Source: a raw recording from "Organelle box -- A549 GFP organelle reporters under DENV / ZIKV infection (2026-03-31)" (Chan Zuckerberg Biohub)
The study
Live A549 human lung adenocarcinoma cells, each well carrying one GFP-tagged organelle marker, were imaged in 3D every 6 h on a spinning-disk confocal, either uninfected or infected with Dengue or Zika virus. No virus dose is given, and no channel reports which cells are infected.

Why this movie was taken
It is one field of an uninfected control well (A6), for comparison with infected wells filmed with the same marker and display settings. Left panel: GFP-tagged RAB11A, a marker for recycling endosomes, shown as a maximum projection that may not span the cells' whole depth. Right panel: the same field in label-free phase, one plane, reconstructed from brightfield. There are only 4 frames, at 0, 6, 12 and 18 h after the first; the archive says filming began a few hours after virus was added to the infected wells. Scale 0.352 µm per pixel. Fluorescence is reduced in size and shown at fixed contrast with gamma 0.7, so the brightest parts can saturate. Bleaching, drift and focus are not corrected. Cells can move, divide or detach unseen between frames. The field was not chosen for what it shows and may be uneventful.

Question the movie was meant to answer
Without virus, how do the RAB11A signal and the cells' number, shape and arrangement compare across the four time points?

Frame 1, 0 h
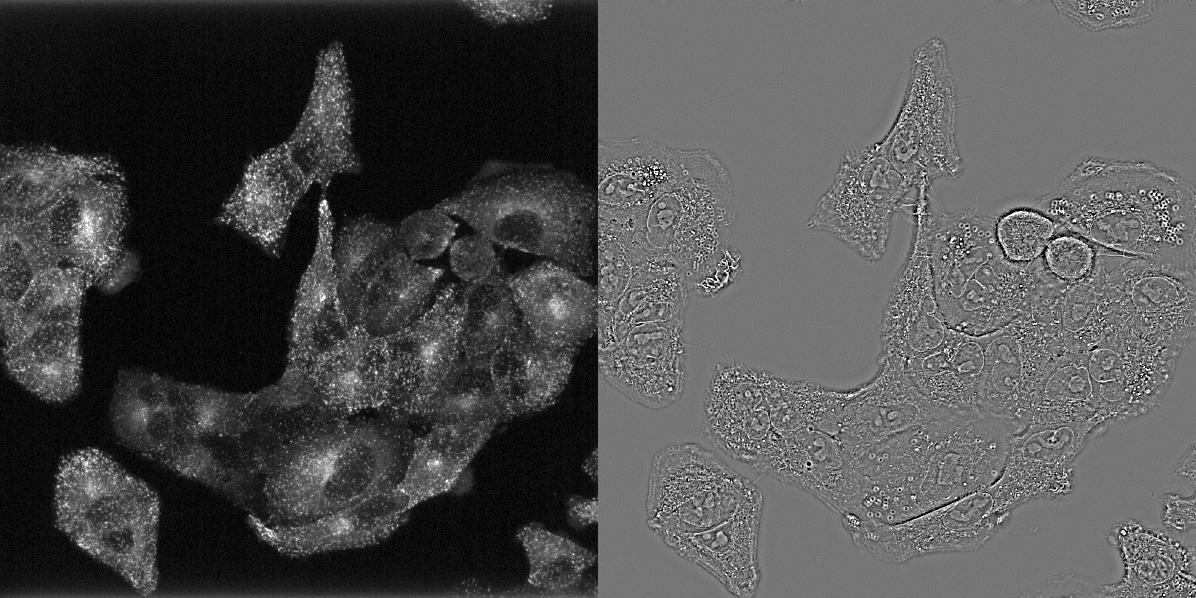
These A549 cells, from a human lung adenocarcinoma, are maintaining ordinary recycling traffic while they spread and adhere in epithelial-like islands. RAB11A is a small GTPase that, in its GTP-bound form, sits on recycling endosomes and recruits motors and tethers that return internalised receptors and adhesion proteins to the plasma membrane. In many cells these carriers cluster around the centrosome and move outward along microtubules. GFP-RAB11A fits that layout here: fine puncta fill the cytoplasm, many cells have a hazier concentration beside a dark nucleus, and puncta gather at some free edges and at the tapered tips of elongated cells. The haze probably mixes crowded vesicles, cytosolic protein and cell thickness. Cells differ in brightness, most likely through tag expression and thickness.

Most cells are flat and well attached, with clear nuclei and nucleoli, in two large islands and small groups, including pairs that could be sisters. Two adjoining cells in the main island are round with dim, diffuse signal; they may be in or just past mitosis, though detachment is possible. A blebbed clump at the left island's edge may be a dying cell.

The series asks how much this organisation, and the island itself, changes over 18 h without virus, the baseline for judging infected wells.

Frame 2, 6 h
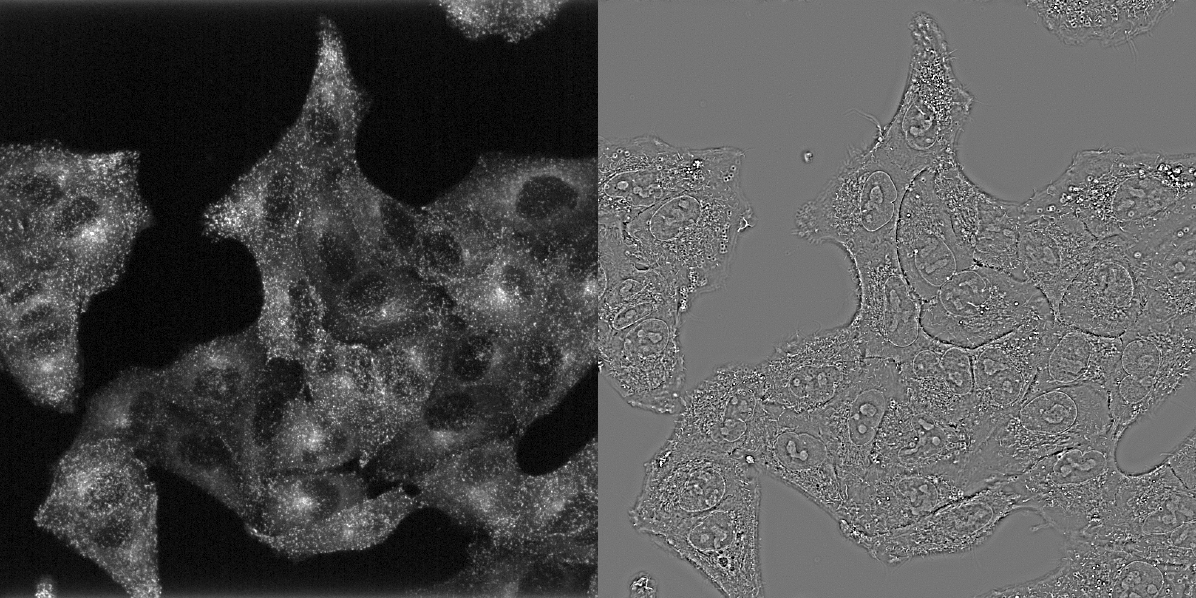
The cells have kept migrating and spreading until the groups around the main island joined it, so that cells cover about 62% of the field, up from 50%. The upper pair, which barely touched the island's tapered tip at 0 h, now joins it broadly; the lower-left pair abuts its flank, and cells at the lower right have closed onto it around a remaining gap. The left island still stands apart, meeting it at most at one corner. Smooth concave free edges suggest actomyosin tension between adhesion points, though actin is unlabelled.

The two round cells are gone, and flat, adjoining nucleated cells occupy roughly their place. That favours a finished division with the daughters re-spreading, but 6 h is too long to trace identities or exclude detachment. The blebbed clump has left the left island's edge, where only small fragments remain. One lower-left cell has a small vacuole-like cluster beside its nucleus.

RAB11A organisation persists despite this rearrangement: dispersed puncta, hazes beside nuclei, and enrichment in some outward-pointing corners. In the uppermost cell its peak has moved away from the nucleus toward the outstretched tip. Recycling carriers probably supply membrane and adhesion receptors there; in A549 cells, recycling of N-cadherin through a RAB effector does support motility (PMC5739595). Cell-to-cell brightness differences also remain, so this uninfected baseline already includes substantial movement.

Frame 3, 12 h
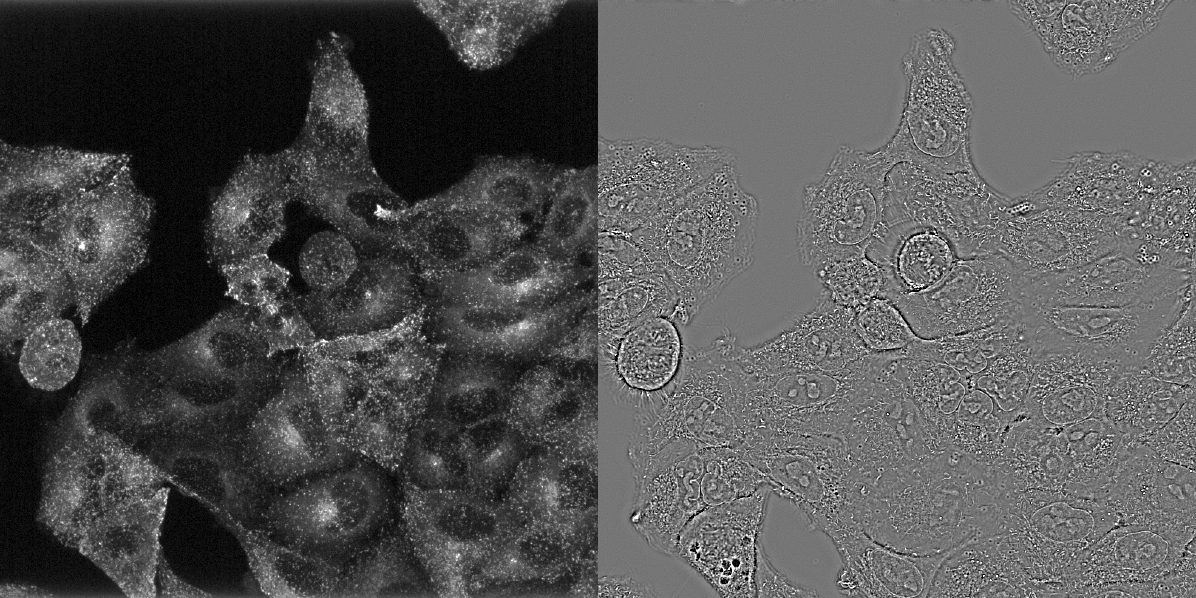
The sheet keeps expanding, to about 69% of the field, while some of its cells probably divide. Two cells, one inside the main island and one at the left island's lower edge, have rounded up to 20–25 µm across. Fine radiating fibres surround both, and the gap beside the central one looks like ground it withdrew from. Such retraction fibres fit mitosis, but cells losing adhesion can form them too (PMC10165398). RAB11A puncta are scattered through both cells with no single juxtanuclear haze. That fits mitotic rearrangement of microtubules but does not prove it: in other cells some recycling membrane stays at the spindle poles (PMC12852427), and no pair of poles stands out here.

Nearby, two small adjoining cells bright with RAB11A along their edges and where they meet could be recent daughters. RAB11 carriers supply membrane during cytokinesis in other cells, but no division was caught here.

Elsewhere the cells have closed the lower-right gap and spread along the lower side. RAB11A in the uppermost cell has drawn back from the tip to beside the nucleus, while a RAB11A-bright patch holding about four clustered nuclei has a bright band along one border, perhaps a ruffle or overlap. Peripheral pools thus shift while most juxtanuclear hazes persist. The lower-left cell with the vacuole-like cluster now holds several large ones, a possible sign of stress even without virus.

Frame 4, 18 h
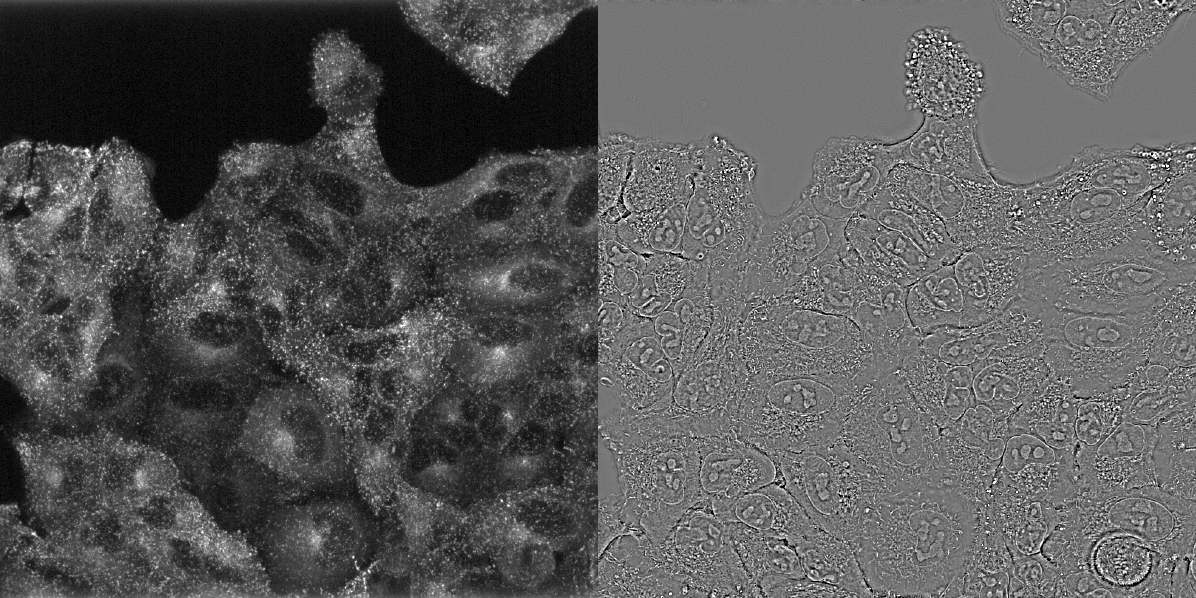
The cells have turned separate islands into a nearly continuous sheet over about 80% of the field. The left island now meets the main island along most of its flank, leaving a notch at the top and a small gap at the left edge, and cells have filled the lower gap. Since 0 h, visible nuclei and rounded cells have risen from about 30 to a little over 50, while the ground per cell stays near 650–750 µm². The sheet has therefore grown mainly by gaining cells, through division, immigration or both, rather than by flattening further.

Both round cells are gone. Near the central one's site, two pairs of adjacent nuclei could each be its daughters, one side by side where it stood and one within the neighbouring outlined territory; a cluster of small nucleated cells fills the left one's site. Both fit mitosis, though division went unseen. A new round cell at the lower right may be entering division. At the left island's top, RAB11A clusters face each other across a narrow cleft. In HeLa cells RAB11 endosomes gather at centrosomes that turn toward the bridge between daughters (PMC8933627), so these may be sisters, or just neighbours.

The cell at the upper tip has rounded into a bleb-covered knob; the neck below it belongs to a cell with its own nucleus. Dying is possible, as is retraction or division.

RAB11A keeps its puncta and juxtanuclear hazes, while the central band and the bright edges of the two small cells have disappeared. Uninfected cells thus multiply or gather and rearrange while their recycling compartment keeps its basic layout.

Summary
A549 cells cycle internalised receptors and adhesion proteins back to their surface through RAB11A endosomes, which in many cells gather near the centrosome and travel outward on microtubules. This field fits that layout, with dispersed puncta and, in many cells, a haze beside the nucleus. At 0 h the cells formed separate islands and small groups, and RAB11A was concentrated at some free edges and tapered tips. By 6 h migration and spreading had joined the neighbouring groups to the main island, and two round cells had been replaced by flat ones. At 12 h two other cells had rounded, their puncta scattered without a single haze. Both had retraction-fibre-like processes, which fit mitosis without proving it. By 18 h both were gone, and pairs or clusters of nuclei near their sites could be daughters, though no division was caught. The left and main islands had by then merged into a nearly continuous sheet, while the uppermost cell had become a blebbed knob.

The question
The movie answers this partly. The RAB11A pattern of puncta and juxtanuclear hazes is recognisable in all four frames, with lasting cell-to-cell brightness differences. Edge enrichment comes and goes: in the uppermost cell it reaches farthest toward the tip at 6 h, and a central border is bright only at 12 h. Signal covers more of the field (about 50, 62, 69 and 80%), yet mean RAB11A signal per covered area changes by less than 10%; it fell by 5–9% in three other uninfected fields, so no clear rise or loss is shown. Visible nuclei and rounded cells rise from about 30 to a little over 50, counted by eye, but division and immigration cannot be separated. Cells go from spread islands with pointed edges to a sheet with few free edges, while the ground per cell stays near 650–750 µm², so crowding is slight. One field, uncorrected bleaching and a projection that may miss depth limit measurement; saturation is negligible.

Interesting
1. RAB11A edge pools change within 6 h. They could mark local membrane or adhesion-receptor delivery, or merely ruffles and overlapping cells. The change is clear, its cause uncertain. Minute-scale imaging with a membrane dye and labelled integrin, with and without RAB11A depletion, would test this.

2. The round cells at 12 h have scattered RAB11A. Mitotic rearrangement of microtubules is likely, but in other cells recycling membrane stays at the spindle poles (PMC12852427), and cells that round through lost adhesion also form retraction fibres (PMC10165398). Rounding itself and projection could also disperse the haze. Imaging every few minutes with DNA and tubulin labels would tell, and would show whether the small cells with bright borders at 12 h, or the facing RAB11A clusters at 18 h, were daughters finishing cytokinesis.

3. Uninfected cells can look stressed: one gains vacuole-like bodies, few at 6 h and large at 12 h, and one is a blebbed knob at 18 h. No similarly vacuolated cell is obvious near the first site at 18 h, so it may have recovered, moved or been lost. Confidence in stress or death is low. Caspase and membrane-permeability reporters, a lysosome dye and faster imaging would help, and scoring many control fields would give the background rate for virus comparisons.

